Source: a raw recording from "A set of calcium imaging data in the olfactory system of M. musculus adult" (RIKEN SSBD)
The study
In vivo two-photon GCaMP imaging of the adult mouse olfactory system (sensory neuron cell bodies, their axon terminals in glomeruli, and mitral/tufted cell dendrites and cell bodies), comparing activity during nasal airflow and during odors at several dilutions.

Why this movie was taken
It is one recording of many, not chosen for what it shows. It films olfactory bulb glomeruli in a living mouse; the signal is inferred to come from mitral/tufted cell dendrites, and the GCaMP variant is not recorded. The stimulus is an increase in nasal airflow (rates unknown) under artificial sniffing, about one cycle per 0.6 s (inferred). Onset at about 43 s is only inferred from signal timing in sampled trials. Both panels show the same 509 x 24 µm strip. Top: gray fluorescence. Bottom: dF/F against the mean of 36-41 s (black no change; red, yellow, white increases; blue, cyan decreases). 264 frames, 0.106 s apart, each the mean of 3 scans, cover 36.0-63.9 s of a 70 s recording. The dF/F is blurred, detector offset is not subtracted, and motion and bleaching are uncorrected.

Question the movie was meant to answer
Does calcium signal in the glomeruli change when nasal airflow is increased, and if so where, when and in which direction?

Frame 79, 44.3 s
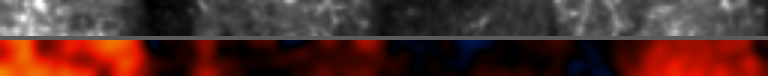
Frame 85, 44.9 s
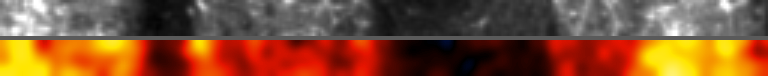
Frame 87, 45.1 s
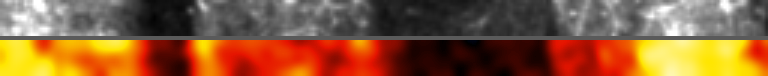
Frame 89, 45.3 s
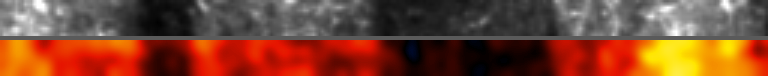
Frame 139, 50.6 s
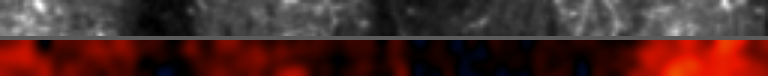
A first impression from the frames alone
Airflow nearly skips a glomerulus that odor drives strongly, while the first glomerulus does the reverse. Seen: the dim middle glomerulus stays within about 5% of baseline while the first rises about 72%. From the notes on the benzaldehyde trial of this field: the dim glomerulus more than doubles its signal, while the first is not excited. Inference: the receptors feeding these glomeruli differ in sensitivity to mechanical flow (or to trace odor in the air), so airflow is a selective stimulus here and not a general gain. There is one trial of each type. Established: glomeruli differ in their airflow responses.

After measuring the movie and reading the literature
One glomerulus answers airflow, another only odor
In one trial of each kind in a living mouse, one patch of the olfactory bulb brightened when nasal airflow rose but was not excited by benzaldehyde, while a second patch barely changed with airflow and nearly quadrupled its signal with benzaldehyde.

What could not be tested comes first: there is one airflow trial and one odor trial, no filtered air and no recording of the sensory axons in this field. The cause of the contrast is therefore untested.

The contrast is clear. Two of five probable glomeruli in the strip show it. With more airflow the first brightens by 71% and the dim one by 6%. With benzaldehyde the first is unchanged and then falls by up to 10%, while the dim one rises 290%. It holds throughout each area: airflow lifts 50 of 51 small blocks in the first area above 20% and none of 69 in the dim one; odor does so in none of 51 and all of 69.

The dim area is not wholly silent. It rises 6-8% at first, also in its interior, in step with its neighbors. Scattered light or surrounding fibers could produce this, and so could a weak real response. 'Nearly skips' is therefore safer than 'skips'.

Could the making of the movie have produced the contrast? Each frame averages three scans, the gray panel is lightly smoothed, compressed in contrast and cut to 8 bits, and I inverted the stated gamma. These can change percentages and spread light by a few micrometers. They cannot make opposite rankings in matched tissue: texture agrees between trials (0.97 and 0.90), excluding saturated pixels or altering the offset leaves the order, and the separately rendered dF/F panel agrees. The file is one excerpt (36-64 s of 70 s) from a figure set, so it may have been picked as a good example.

Areas that already pulse with each sniff tend to respond more to airflow (rho 0.90, five areas, one-sided p=0.042). Against this, the fourth area hardly pulses yet rises 31%. The last area responds strongly to both stimuli, so airflow and odor are not generally opposed (rho -0.40). A uniform gain is excluded; gain on existing sniff input is not.

Sensory neurons that differ in mechanical sensitivity are the likeliest cause (0.65), with trace odor next (0.25). Two reports count against an easy mechanical reading: rat units fired alike at basal and high deodorized flow, and clean air excited few cells elsewhere.

The nearest paper opened, PMC13116878, says airflow responses vary between glomeruli. The likely source, Iwata and colleagues 2017, could not be read. I judge this a real example of a known effect; only the five-area link to resting pulsing might be new, and it is weak.

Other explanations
1. Trace odor in the air, delivered faster at higher flow. For: areas already follow sniffs; no filtered-air control; clean-air responses were rare in PMC6597857. Against: ambient odor contributes little to resting activity in PMC13116878 (awake mice). Likelihood 0.25. 
2. Gain on existing sniff input. For: rho 0.90, n=5. Against: G4. Compatible with the best explanation; likelihood 0.4 as a description. 
3. Bulb inhibition hides airflow input to dim. For: rise ends by 46.5 s. Against: no sustained dip (-0.1 and +0.9%). A dim baseline could hide one. Likelihood 0.1. 
4. Depth, drift or bleaching between trials. Against: matched texture, baseline lower by a similar factor in all areas (0.77-0.84). Likelihood under 0.03. 
5. Display scaling, offset or saturation. Against: checks. Likelihood under 0.02. 
6. Dim has a higher flow threshold, or its 6% rise is a weak real response. Not excluded; about 0.3, and it would weaken 'skips' but leave the contrast. 
7. Trial-to-trial variation: cannot be measured with one trial each; about 0.1. 
8. G1's fall in odor as lateral inhibition: seen but drift not excluded; 0.4.

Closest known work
Nearest opened: PMC13116878 (passages). Same: glomeruli differ in airflow drive; it also reports, citing others, that amplitudes vary by glomerulus. Differs: awake resting maps with nose plugging; the passages read show no airflow/odor reversal in one field. Left as new to print, as far as I could read: only this one pair and the n=5 link between resting sniff pulsing and airflow response. 
PMC3027679 (passages): rat mitral/tufted units. Same: cells whose odor response changed with flow were not systematically those whose spontaneous activity did. Differs, and counts against: firing fell at low flow but basal and high did not differ. 
PMC6597857 (passages): clean air excited 22/231 tufted and 0/89 mitral cells. Same: only some cells driven. Differs: cell bodies, no flow step, rarer than the 4 of 5 areas here. 
PMC8007577 (passages): attributes respiratory drive mainly to mechanosensitivity, citing Grosmaitre 2007. 
Connelly 2015: seen only as a citation in a check, not opened.

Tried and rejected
Rejected: offset, saturation, depth or drift. Sustained suppression of dim by airflow: not found. General inverse tuning: 25 segments rho -0.34, p=0.10, 5 areas -0.40. My first draft said that the dim transient was strongest at its edges and so was spill-over; the interior also rises 6.1%, so spill-over is only one option. My first draft treated segments as the main evidence; they are neighbours on smoothed data, so the 5-area test now leads. Lateral inhibition of G1 in odor: unresolved. Odor phase shift of G5 against G1 (about -42 to +17 degrees): one trial, frames 0.106 s apart, not pursued. First drift script stopped on an argument error and was rerun.

